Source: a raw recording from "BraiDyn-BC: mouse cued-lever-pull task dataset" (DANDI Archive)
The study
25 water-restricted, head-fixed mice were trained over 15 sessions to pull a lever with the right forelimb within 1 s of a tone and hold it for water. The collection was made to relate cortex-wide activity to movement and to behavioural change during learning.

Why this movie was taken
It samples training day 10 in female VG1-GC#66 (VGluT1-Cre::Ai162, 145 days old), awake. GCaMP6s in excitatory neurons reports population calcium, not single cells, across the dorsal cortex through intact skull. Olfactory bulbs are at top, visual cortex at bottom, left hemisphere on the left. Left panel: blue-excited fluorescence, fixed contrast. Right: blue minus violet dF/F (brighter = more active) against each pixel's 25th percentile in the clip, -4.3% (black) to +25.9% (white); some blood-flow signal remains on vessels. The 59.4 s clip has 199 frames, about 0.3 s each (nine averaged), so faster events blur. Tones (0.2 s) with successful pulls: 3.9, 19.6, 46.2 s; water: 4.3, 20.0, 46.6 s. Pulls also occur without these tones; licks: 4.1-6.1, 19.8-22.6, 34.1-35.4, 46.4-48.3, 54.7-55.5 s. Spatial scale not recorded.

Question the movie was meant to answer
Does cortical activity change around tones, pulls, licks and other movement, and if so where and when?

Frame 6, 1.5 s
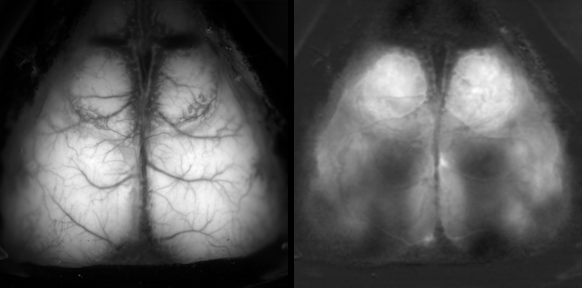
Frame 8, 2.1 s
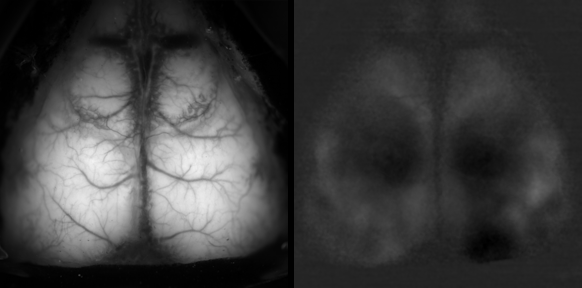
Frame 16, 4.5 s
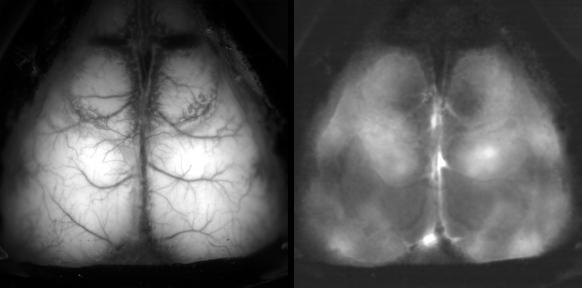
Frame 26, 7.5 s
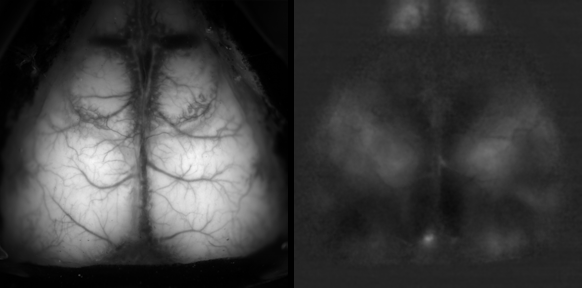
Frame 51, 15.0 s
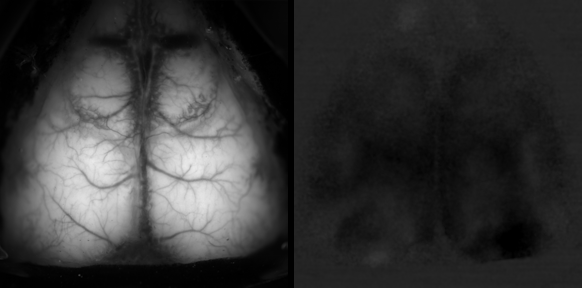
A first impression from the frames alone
Near-synchronous bilateral frontal-lateral burst that largely spares the limb areas, recurring 29 s apart. Seen: at 1.5 s and again at 30.6 s, frontal motor cortex on both sides goes from near reference to among the brightest tissue within one 0.3 s frame. Lateral and retrosplenial cortex join, while two rounded sensorimotor territories stay much dimmer. The first burst has no recorded pull or lick; the second begins around an uncued pull, after the same frontal and lateral patches were already faintly raised at 30.3 s. The near-identical map suggests a discrete network event rather than a graded movement response. Established: brief symmetric frontal flashes occur as epileptiform events in some GCaMP6 lines. Inference: whisking, orienting or an arousal burst could also select this network and exclude limb cortex.

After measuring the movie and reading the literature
Brief two-sided frontal brain flash during quiet moments
Twice in a minute both frontal sides of this mouse's cortex flared for about a second or less while two central patches rose far less; 17 bursts with a similar map were counted in five of six movies, 12 of them beside a lever pull, so most look movement-related, but the clearest ones have no recorded movement and their cause is untested.

Not testable here, so stated first: what causes the bursts. That needs face video, the 30 Hz data and electrical recording, none of which these clips contain.

What is seen is firm. In 2 of 2 named moments frontal cortex on both sides brightened within one 0.3 s frame: from -1% to 23% at 1.5 s, and from about 3% to 16% at 30.6 s, the two largest frontal steps of 198. Lateral and retrosplenial cortex joined. Two central territories, brightest during pulling and licking, rose only 0.29 and 0.49 as much; in the second event they reached 9% a frame later. The onset maps correlate at 0.78, and barely with the pull map. The blue image steps equally, the olfactory bulb does not, and nothing shifted. Averaging blurs duration and order but cannot create the jump.

A matching map recurs. Counting bursts with r>0.7 and a frontal step of at least 6%, there are 17 in five of six movies and three of four mice; mouse #60 has none. Of the 17, 12 sit beside a lever pull, where about 4 are expected by chance (p=0.0006). In the day-1 rest movie, which supplies 8 of the 17, sizes are graded rather than all-or-none. This favours a brief movement or arousal burst, such as the whisker and body twitches known from other work. I put it at 50%.

Several measurements go the other way. Five of 17 bursts have no nearby pull, among them the largest and the best-matching. The load sensor was not raised at either event in this clip. Only 1 of 18 pulls here produced a large frontal step. Over all large steps, pull coincidence is significant in only one of this mouse's three movies. Low limb activity before the burst holds here but not on day 1, so I do not claim bursts generally start from quiet.

An interictal-like discharge therefore stays at about 25%. All 8 frames with frontal steps over 13% come from mouse #66, one of four, although only 4 have this map. The nearest known paper, PMC5604087, describes brief, large, bilateral antero-lateral flashes tied to electrical spikes in other GCaMP6 lines. Against it are two events in this minute, unequal durations, varied maps and graded sizes. The dataset authors report no such activity; their supplementary screen was not available.

What remains new is small: similar-looking bursts in a line absent from that paper's table, mostly beside lever pulls. The deciding test is this mouse's full-rate imaging aligned to its face video, with frontal field potentials in the same line.

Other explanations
(1) Interictal-like hypersynchronous event, about 25%. For: bilateral, 24% in one frame, short, antero-lateral with weaker retrosplenial, resembling PMC5604087; steps over 13% in 1 of 4 mice; day-1 prominences up to 35% with widths 0.46-0.8 s and 12 steps of at least 8% in 60 s; the clearest events lack a pull. Against: only 2 in 60 s here; durations differ (0.5, 1.0 s); large #66 flashes vary from frontal-only to cortex-wide; graded sizes; 12 of 17 near pulls (though a discharge could itself jerk the lever); authors report none. Deciding test (LFP, full-rate prominence-width plot) could not be run.
(2) Initiation burst for an uncued pull, about 13%. For: event 2's faint precursor; 12 of 17 near pulls. Against: event 1 and four others have no pull; cued-pull map differs; most pulls here give no such step.
(3) Internal network burst without movement, about 10%. For: event 1 has no recorded movement. Not separable from (1) or an unseen twitch.
(4) Optical, motion or blood artefact, about 2%: contradicted by checks. Light scatter could inflate the small limb rise.

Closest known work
Nearest: PMC5604087 (opened), brief large bilateral antero-lateral widefield flashes identified with LFP spikes in some GCaMP6 lines. Same: bilateral, >10%, brief, weaker in retrosplenial. Differs: rate about 0.1-0.5 Hz; VGluT1-Cre::Ai162 is not in its incidence table (Slc17a7-Cre;Ai95 0/7, Slc17a7-Cre;Camk2a-tTA;Ai93 1/5); it had LFP. Left as new: only that similar-looking bursts are seen in one mouse of a line not in that table, here mostly beside lever pulls.
PMC13326863 (passages opened): brief whisking with whole-body twitch and pupil dilation outside locomotion. Same: a candidate behaviour lever and lick sensors would miss. Differs: two-photon in auditory cortex, no dorsal map.
PMC9671502 (passages opened): widefield activity before self-initiated lever pulls. Differs: limb somatosensory cortex generally most informative; multi-second changes rather than flashes.
PMC12307678 (opened): source dataset.
PMC12871110 (not opened; abstract): cortical motifs around spontaneous forepaw movement.

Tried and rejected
Lamp flash, duplicated frames, image shift, saturation, violet origin: rejected. 'No limb response': rejected. 'Near-identical maps': weakened, r 0.78. 'Discrete event': the gap in this clip (24, 13, under 6) supports it, the day-1 rest movie does not. Pull coincidence of all large frontal steps (at least 8%): significant only on day 1 (10 of 12, p=0.010); 1 of 2 here and 1 of 2 on day 7, not significant. For day-1 steps over 13%: 4 of 5, p=0.061 in the wide window, 0.005 and 0.012 in narrower ones. The matched-map test (12 of 17) gives the same count with a -0.1 to +0.4 s window (chance 2.3). Pooled p values depend on post hoc thresholds and 8 of the 17 bursts come from one movie. Order of areas within 0.3 s not resolvable.

